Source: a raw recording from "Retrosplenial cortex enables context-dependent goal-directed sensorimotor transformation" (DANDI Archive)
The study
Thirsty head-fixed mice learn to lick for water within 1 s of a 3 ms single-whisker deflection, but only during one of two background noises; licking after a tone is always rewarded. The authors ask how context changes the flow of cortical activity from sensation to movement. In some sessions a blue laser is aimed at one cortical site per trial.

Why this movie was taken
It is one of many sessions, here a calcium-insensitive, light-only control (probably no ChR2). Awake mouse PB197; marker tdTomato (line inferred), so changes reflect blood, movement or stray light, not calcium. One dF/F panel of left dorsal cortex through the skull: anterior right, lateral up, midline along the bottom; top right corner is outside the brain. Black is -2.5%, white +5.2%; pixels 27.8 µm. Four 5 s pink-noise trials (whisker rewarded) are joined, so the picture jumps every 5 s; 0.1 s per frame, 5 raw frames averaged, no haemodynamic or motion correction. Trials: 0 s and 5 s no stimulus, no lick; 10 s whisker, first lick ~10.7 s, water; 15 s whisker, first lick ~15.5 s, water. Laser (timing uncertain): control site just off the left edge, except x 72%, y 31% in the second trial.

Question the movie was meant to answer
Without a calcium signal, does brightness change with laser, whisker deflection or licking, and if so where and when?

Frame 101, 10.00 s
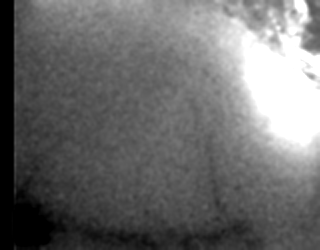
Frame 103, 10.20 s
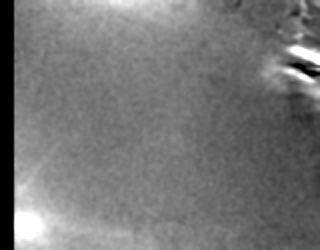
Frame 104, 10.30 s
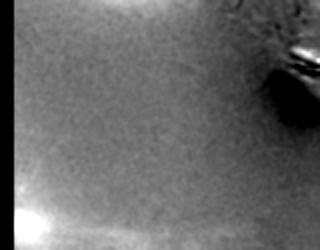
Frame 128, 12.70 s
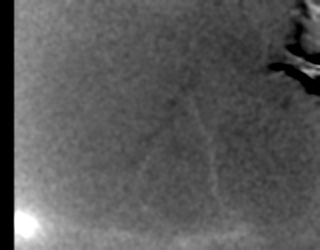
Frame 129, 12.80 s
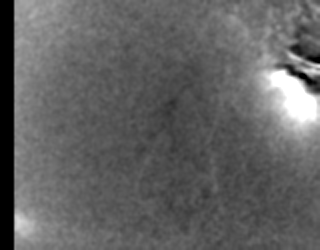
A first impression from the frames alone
Pre-lick frontal collapse and posteromedial rise about 0.2 s after each whisker deflection, without a calcium indicator. Seen: in both whisker trials the bright frontal margin becomes dark at 10.1-10.3 and 15.2-15.3 s, and posteromedial cortex and the sinus band go from dark to bright, all before the first licks (~10.7, ~15.5 s). At 15.1 s posteromedial cortex has already lost its darkness while the frontal patch is still bright, so the posterior end may lead by about 0.1 s. Established: tdTomato does not report calcium, and neurally driven blood flow is too slow for this. Inference: a fast stimulus-evoked body, whisker or startle movement moves the brain or its venous blood. With a calcium indicator it could pass for pre-lick frontal suppression plus retrosplenial activation. Similar swings occur without stimulus (4.2, 7.3 s), and only two trials are shown.

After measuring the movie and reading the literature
A cue shifts brain brightness without calcium, before licking
In three mice whose brain fluorescence cannot report nerve activity, the front edge of the cortex darkened and the back midline brightened about 0.1-0.5 s after all nine cues that led to a lick, before the tongue was logged at the spout; a cue-triggered movement that shifts the brain or squeezes its veins is the likely but untested cause.

These mice carry a red protein that cannot report calcium, yet their cortical image changes strongly after a cue they respond to. What could not be tested comes first: there was no body video, no raw 20 ms data and no registration, and only two whisker trials lacked a recorded lick. The cause is therefore inferred.

What is seen is firm for these excerpts. In both whisker trials of the main clip the frontal margin falls by about 6% and the posteromedial corner and sinus rise by about 5% within 0.3 s, before the logged lick. Over five tdTomato clips from three mice, the joint swing follows 9 of 9 cues that led to a lick (8 whisker, 1 tone) and 0 of 8 no-stimulus onsets; random timing reached at most 5 of 9. The main clip alone would be weak evidence: spontaneous swings with the same map (r = 0.99) fill 12% of its uncued windows. One of two whisker trials without a recorded lick also swung, late.

The first reader's view, a fast cue-evoked non-neural movement, mostly holds, but it is not whisker-specific because one tone trial gives the same map. My own first leaning, that the swing tracks the lick itself, did not survive a check. The apparent correlation with lick latency (0.74) comes from differences between mice; within mice it is 0.29 or negative, and in PB197 the frontal swing varies by 0.04 s from the cue against 0.19 s from the lick. A cue-locked movement, such as the jaw opening the paper places at about 103 ms, fits; startle is not excluded. 'Pre-lick' means only before spout contact.

Venous emptying is plausible: the sinus brightens, and veins brighten clearly in PB195, weakly in PB197 and not in PB198. Frontal darkening is unexplained. A posterior lead is unproven: three of ten swings, seven ties, heavy clipping.

The source paper says its dynamics were absent in tdTomato mice, focusing on the first 120 ms; its supplement may plot the early part. These clips do not overturn that. Nearest known work is from the same laboratory, which reported positive midline and frontal signals in tdTomato mice (PMC8285666). Others name licking as a main mover of the brain (PMC12119086) and show rapid midline vein emptying at movement onset (PMC11931294). What remains new is the opposed, cue-locked, single-trial map. Whole sessions at 20 ms with video and many misses would settle it.

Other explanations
1. Startle-like or whisker reflex movement unrelated to licking: about 0.2 (counted separately from the best reading's lick-preparation part only loosely; the data do not separate them). For: cue-locked (SD 0.04 s in PB197), onset within 0.1-0.2 s, late swing in 1 of 2 trials without a recorded lick. Against: tone also works, so it is not whisker-specific; the other no-lick whisker trial had none; PB198 is slower (0.41-0.47 s front), long for startle.

2. Neurally driven blood flow for the fast phase: about 0.02. Too fast; occurs without a cue. A slower whole-cortex darkening later in many hits (main 11.1-12.3 s, about 16 s) could be blood flow or continued movement.

3. Laser or stray light: about 0.02. No-stimulus laser trials have no joint swing (0 of 7); movie 332 without laser has it in 2 of 2 cues. Laser timing in the main clip is uncertain.

4. Splice, clock or display artefact: about 0.02. Main-clip trials start at the cue, with one baseline frame; but its no-stimulus starts (0, 5 s) do not swing and clips with 1 s pre-cue agree.

5. Chance alignment of spontaneous swings: possible for the main clip alone (base rate 12%), unlikely overall (at most 5 of 9 by random timing).

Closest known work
Nearest: PMC8285666 (opened at matching passages). Same laboratory, similar red widefield imaging and tdTomato controls in a whisker-lick task; reports 'positive intrinsic optical signals' in midline and frontal regions of tdTomato mice, smaller than with RCaMP, and no clear response to the whisker stimulus. Same: calcium-free midline rise during the task. Differs: frontal sign (here the margin falls), delayed licking, no single-trial opposed map described in the passages read. What is left as new: the opposed frontal-posteromedial map on single trials, cue-locked and before spout contact.

PMC12119086 (opened): GFP-only signals with behaviour; says locomotion onset, chewing and licking most strongly move the brain relative to the skull. No licking-evoked widefield map found in the parts read.

PMC11931294 (opened): fast blood decrease in sagittal-sinus draining and meningeal veins at locomotion onset. Same sign as a midline brightening; locomotion and reflectance, no frontal counterpart.

PMC4181491: search result only, not opened; dural vessels constrict in locomotion.

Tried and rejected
Lick-locked timing: not supported (within-mouse r 0.29 and -0.32). Posterior lead as fact: not upheld (3 of 10 earlier, 7 tied, clipped). Laser, splice and chance: rejected as above. Uniform venous brightening: not upheld across mice. Pure rigid shift: undecided, no raw images to register. Contamination in calcium mice: not testable with the one jRGECO1a clip. Three searches for brain motion coupled to the abdomen found nothing relevant.

Could processing make it? Five-frame averaging, smoothing and percentile subtraction cannot create opposite, cue-timed changes of 5-6%, but averaging limits onset to 0.1 s, clipping flattens plateaus, the per-pixel percentile sets which state looks bright or dark, and the excerpts are a few chosen trials, so 9 of 9 may not hold over whole sessions.

